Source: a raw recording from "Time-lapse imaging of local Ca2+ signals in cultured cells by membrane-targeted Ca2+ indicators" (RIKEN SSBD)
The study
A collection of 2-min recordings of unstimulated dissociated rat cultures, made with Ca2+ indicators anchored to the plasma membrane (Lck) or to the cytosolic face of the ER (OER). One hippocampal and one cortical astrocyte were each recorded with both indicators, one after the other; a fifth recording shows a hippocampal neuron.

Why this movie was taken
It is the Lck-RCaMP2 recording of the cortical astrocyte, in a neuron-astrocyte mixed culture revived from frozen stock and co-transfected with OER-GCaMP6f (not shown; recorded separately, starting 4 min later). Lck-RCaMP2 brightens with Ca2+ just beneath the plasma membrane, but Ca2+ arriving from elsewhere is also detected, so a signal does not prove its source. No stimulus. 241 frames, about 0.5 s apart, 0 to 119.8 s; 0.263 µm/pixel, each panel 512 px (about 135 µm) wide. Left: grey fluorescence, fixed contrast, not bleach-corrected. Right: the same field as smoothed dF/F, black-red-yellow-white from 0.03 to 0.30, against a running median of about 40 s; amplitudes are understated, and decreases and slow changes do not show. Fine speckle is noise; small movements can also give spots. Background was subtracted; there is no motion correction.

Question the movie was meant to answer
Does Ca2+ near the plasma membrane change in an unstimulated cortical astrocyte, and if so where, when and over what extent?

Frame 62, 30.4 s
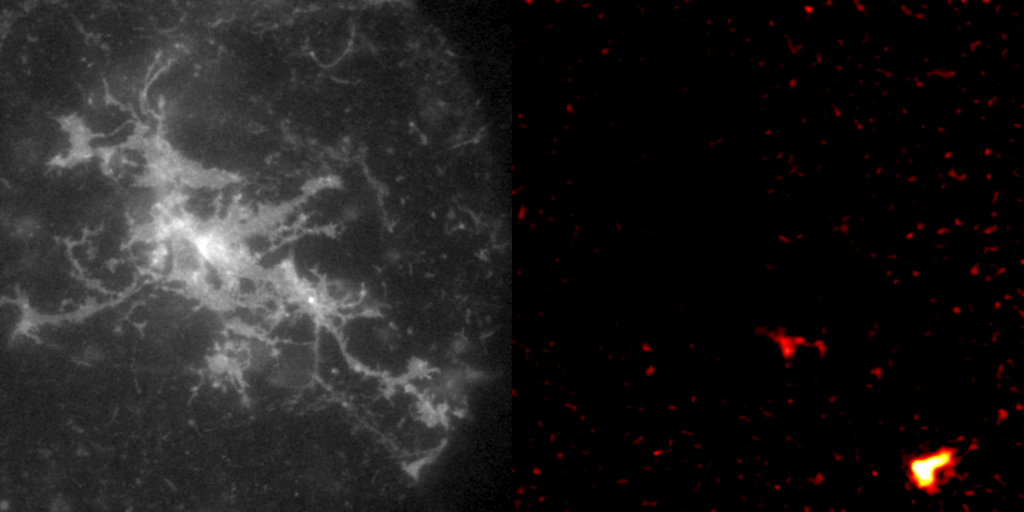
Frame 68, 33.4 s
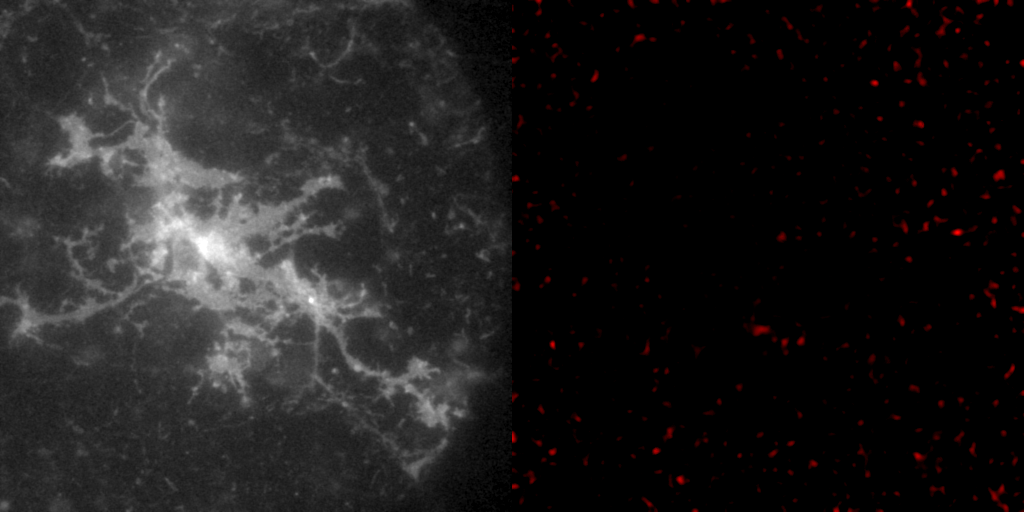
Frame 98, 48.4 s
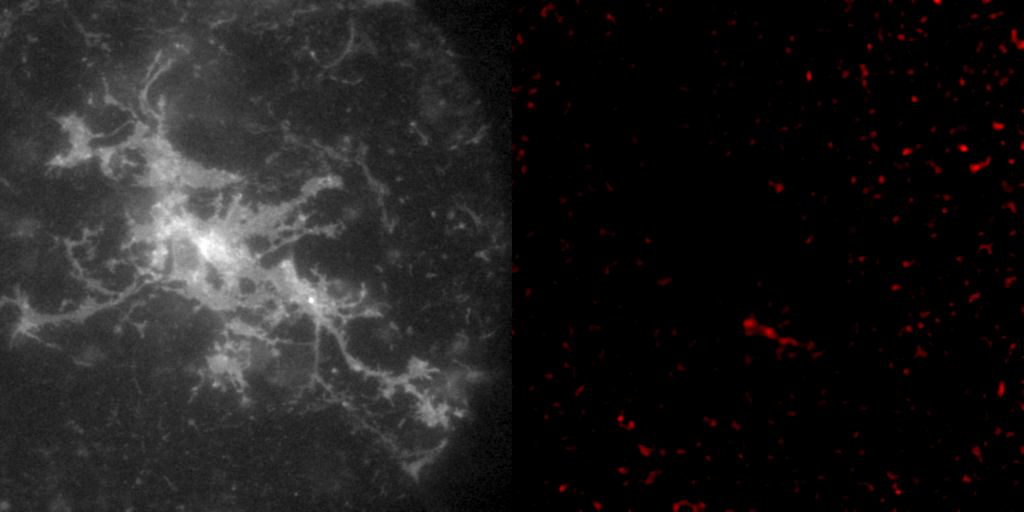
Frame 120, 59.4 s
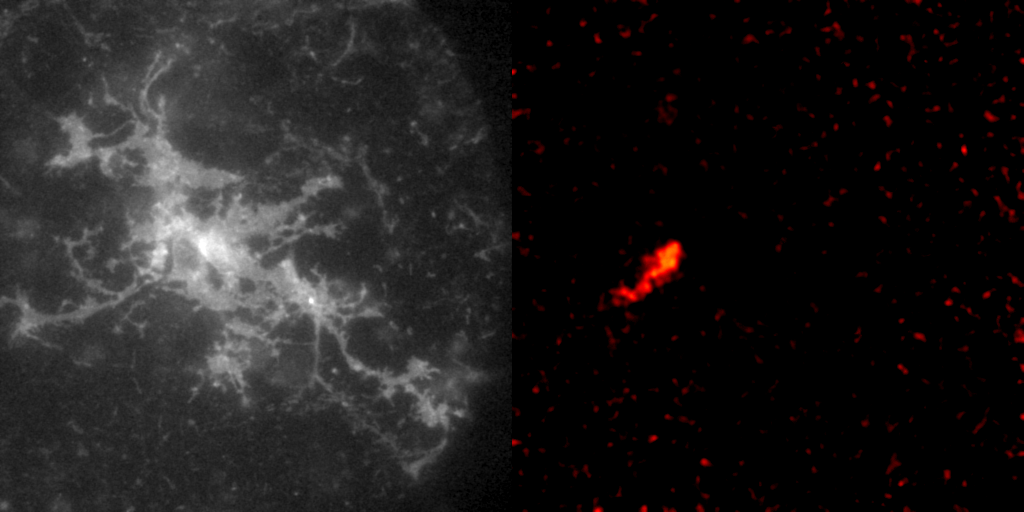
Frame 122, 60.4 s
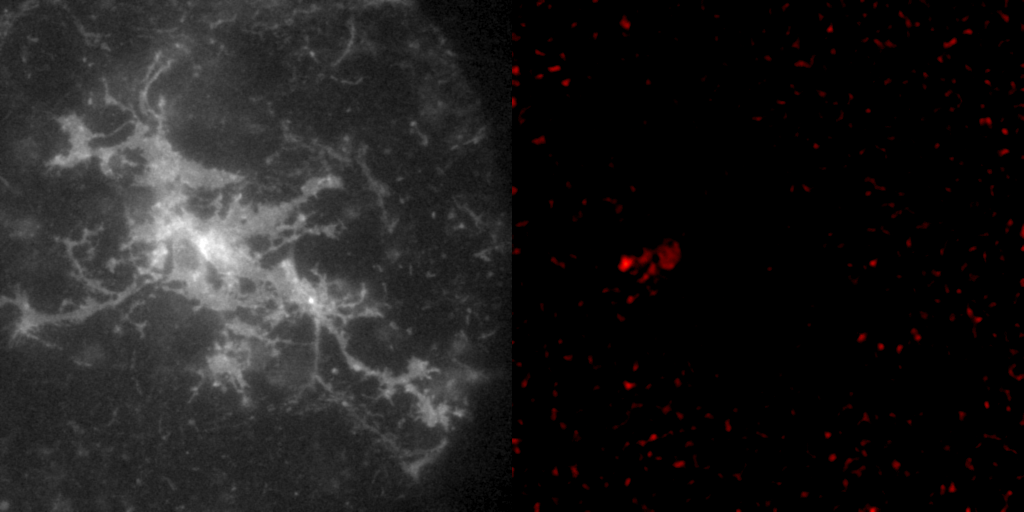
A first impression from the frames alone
A fine-process site fires five times, each time spreading from the same outer end toward the soma. Seen: at 29.5, 46.4, 56.4, 80.9 and 118.8 s Ca2+ rises first at the end farther from the soma. About 1-1.5 s later it is strongest some 9-12 µm nearer the soma, and it never enters the soma's centre. In the 80.9 s event the first end is already fading when the second lights up. Known: passive dilution cannot leave the later end strongest. Inference: this is a polarised relay between at least two channel clusters, moving at several µm per second, with a fixed initiation site such as a synaptic contact or an ER-membrane contact. The gaps are irregular (about 10-38 s), so the direction is fixed while the timing is not.

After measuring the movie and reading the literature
A calcium flash repeatedly passes along one branch
In one unstimulated rat astrocyte, one fine branch lit up with calcium in the same order in 5 of 5 flashes (a junction first, then a wider part about 10 µm nearer the cell body roughly 1 s later), while a sixth, weaker flash stayed at the junction; what carries it is untested.

What would settle the cause cannot be tested here: there is no receptor block, no Ca2+-free medium, no synapse marker and no simultaneous ER recording. The one mechanistic test available, passive diffusion, is rejected in 3 of 5 events only.

What is seen is firm but small: one branch of one cell. Two places were measured in the grey images: A, where fine arms meet, and B, a wider pad about 10 µm nearer the soma. A rises at 29.5, 46.4, 56.4, 80.9 and 118.8 s, and B follows by 0.7-1.4 s in 5 of 5 events. B never fires without A. Soma and background stay quiet, and the field does not shift by a relevant amount. Light smoothing and frame-wide background subtraction could not create such a delay. The first reader's times, distance and order are right.

Some details need correcting. A is a junction rather than the outer end, and signal also runs outward from it. B is brighter than A when it ignites in 4 of 5 events, but its peak exceeds A's own peak in only 2 of 5. A sixth event at about 109 s stays at A and its side arms. It is the weakest of six (7.6% against 9.2-19.6%), which hints at a threshold, but it is one case, and the largest A event gave the smallest B.

In three events B jumps from almost nothing to near its maximum within one frame, once while A fades. A delayed step leaves 2-9% of B's power unexplained there, diffusion 19-26%. The events at 46.4 and 118.8 s fit diffusion as well or better, and gains of 1 or less fit nearly as well as larger ones. A second source at B is thus the likelier reading, inferred rather than shown. Store release, entry, or a neuron driving A and then B all remain open. An ER strand runs through both sites, but the ER recording minutes later has no event there. Channel clusters, synapses and membrane contacts go beyond the data.

Fixed order is not clearly general: of four repeatedly active sites examined, only this one shows it, and the left site's bursts start in varying places.

The record reports none of this. The nearest paper opened shows spontaneous astrocyte Ca2+ starting at one node and appearing later in neighbours, with the same doubt about external drive. What is left as new is one branch followed through five same-order events and one that did not spread. Interest is moderate. Faster simultaneous Lck and OER imaging, with IP3-receptor block, would be the useful next step.

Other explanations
1. Sequential external drive (axon or transmitter/ATP reaching A before B, or B less sensitive): about 15%. For: neurons present; cannot be told from an internal wave here. Against: activity follows the branch and its ER strand.
2. A common signal such as IP3 spreading along the branch, B answering with longer latency: about 12%. For: A can fade before B rises; A size does not predict B size. Against: one A-only event, though it was the weakest. Overlaps with the best explanation.
3. Passive Ca2+ diffusion from A: about 8%. For: fits 46.4 and 118.8 s as well as or better than a step. Against: fits 3 of 5 clearly worse, and B exceeds A at ignition in 4 of 5. dF/F is not concentration and baselines differ (71 vs 103).
4. Movement, focus or display processing: about 2%. Pre/during shift at most 0.02 px measured (y under-recovered); signal is in the grey panel; background ROI quiet.
5. A and B independent: about 1%. No B-only event.

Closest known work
PMC7170846 (Arizono 2020; opened; figures not viewable): nearest. Same: spontaneous astrocyte Ca2+ starts at one node and appears later in neighbouring shaft and node (84% of multi-node events), most events stay confined, and internal wave vs sequential external drive is left open; Fig. 7b,d,f,g captions suggest comparable traces. Differs: slices, cytosolic GCaMP6s, nodes about 1 µm apart. Left as new: one branch followed through 5 same-order events and 1 non-spreading event, seen in the passages read as not reported there.
PMC11089000 (Rupprecht 2024; opened): average delay from distal processes to soma over seconds in vivo, conditional on arousal; here the soma stays quiet.
PMC11062919 (opened): propagating events are a small subset of spontaneous cortical astrocyte activity; no repeated-site analysis in the passages read.
PMC2762904 (opened): no match to searched words. PMC7438061 (opened): local transients in oligodendrocyte branches; matched passage has no propagation data.
PMC6726244, PMC10013067, PMC11649242: listing only. Older reports of amplification sites along glial processes are from memory and were not found.

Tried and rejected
Processing: the grey panel is lightly smoothed, 8-bit, gamma-coded and background-subtracted with one value per frame. None of these can delay one site against another by 1 s; order was read from single events, not averages or the dF/F panel. ROIs were placed after seeing the events, so amplitudes may be somewhat favourable.
My first draft said diffusion needs gains of 1.6-18; a wider grid shows gains of 1 or less fit nearly as well, so that claim is withdrawn.
Is fixed order general? Not clearly: at the left site (about 80,250) four bursts start at (79,256), (85,236), (96,248) and (80,240) with no common path; the sites near (325,288) and (327,229) show mostly stationary bursts or bursts centred elsewhere in the box (centroids only). So the claim covers 1 of 4 repeatedly active sites examined.
First activity count used wrong rows; low-threshold listing was swamped by noise and redone. Relay in the OER movie: not present. First shift control was poorly recovered, so repeated.

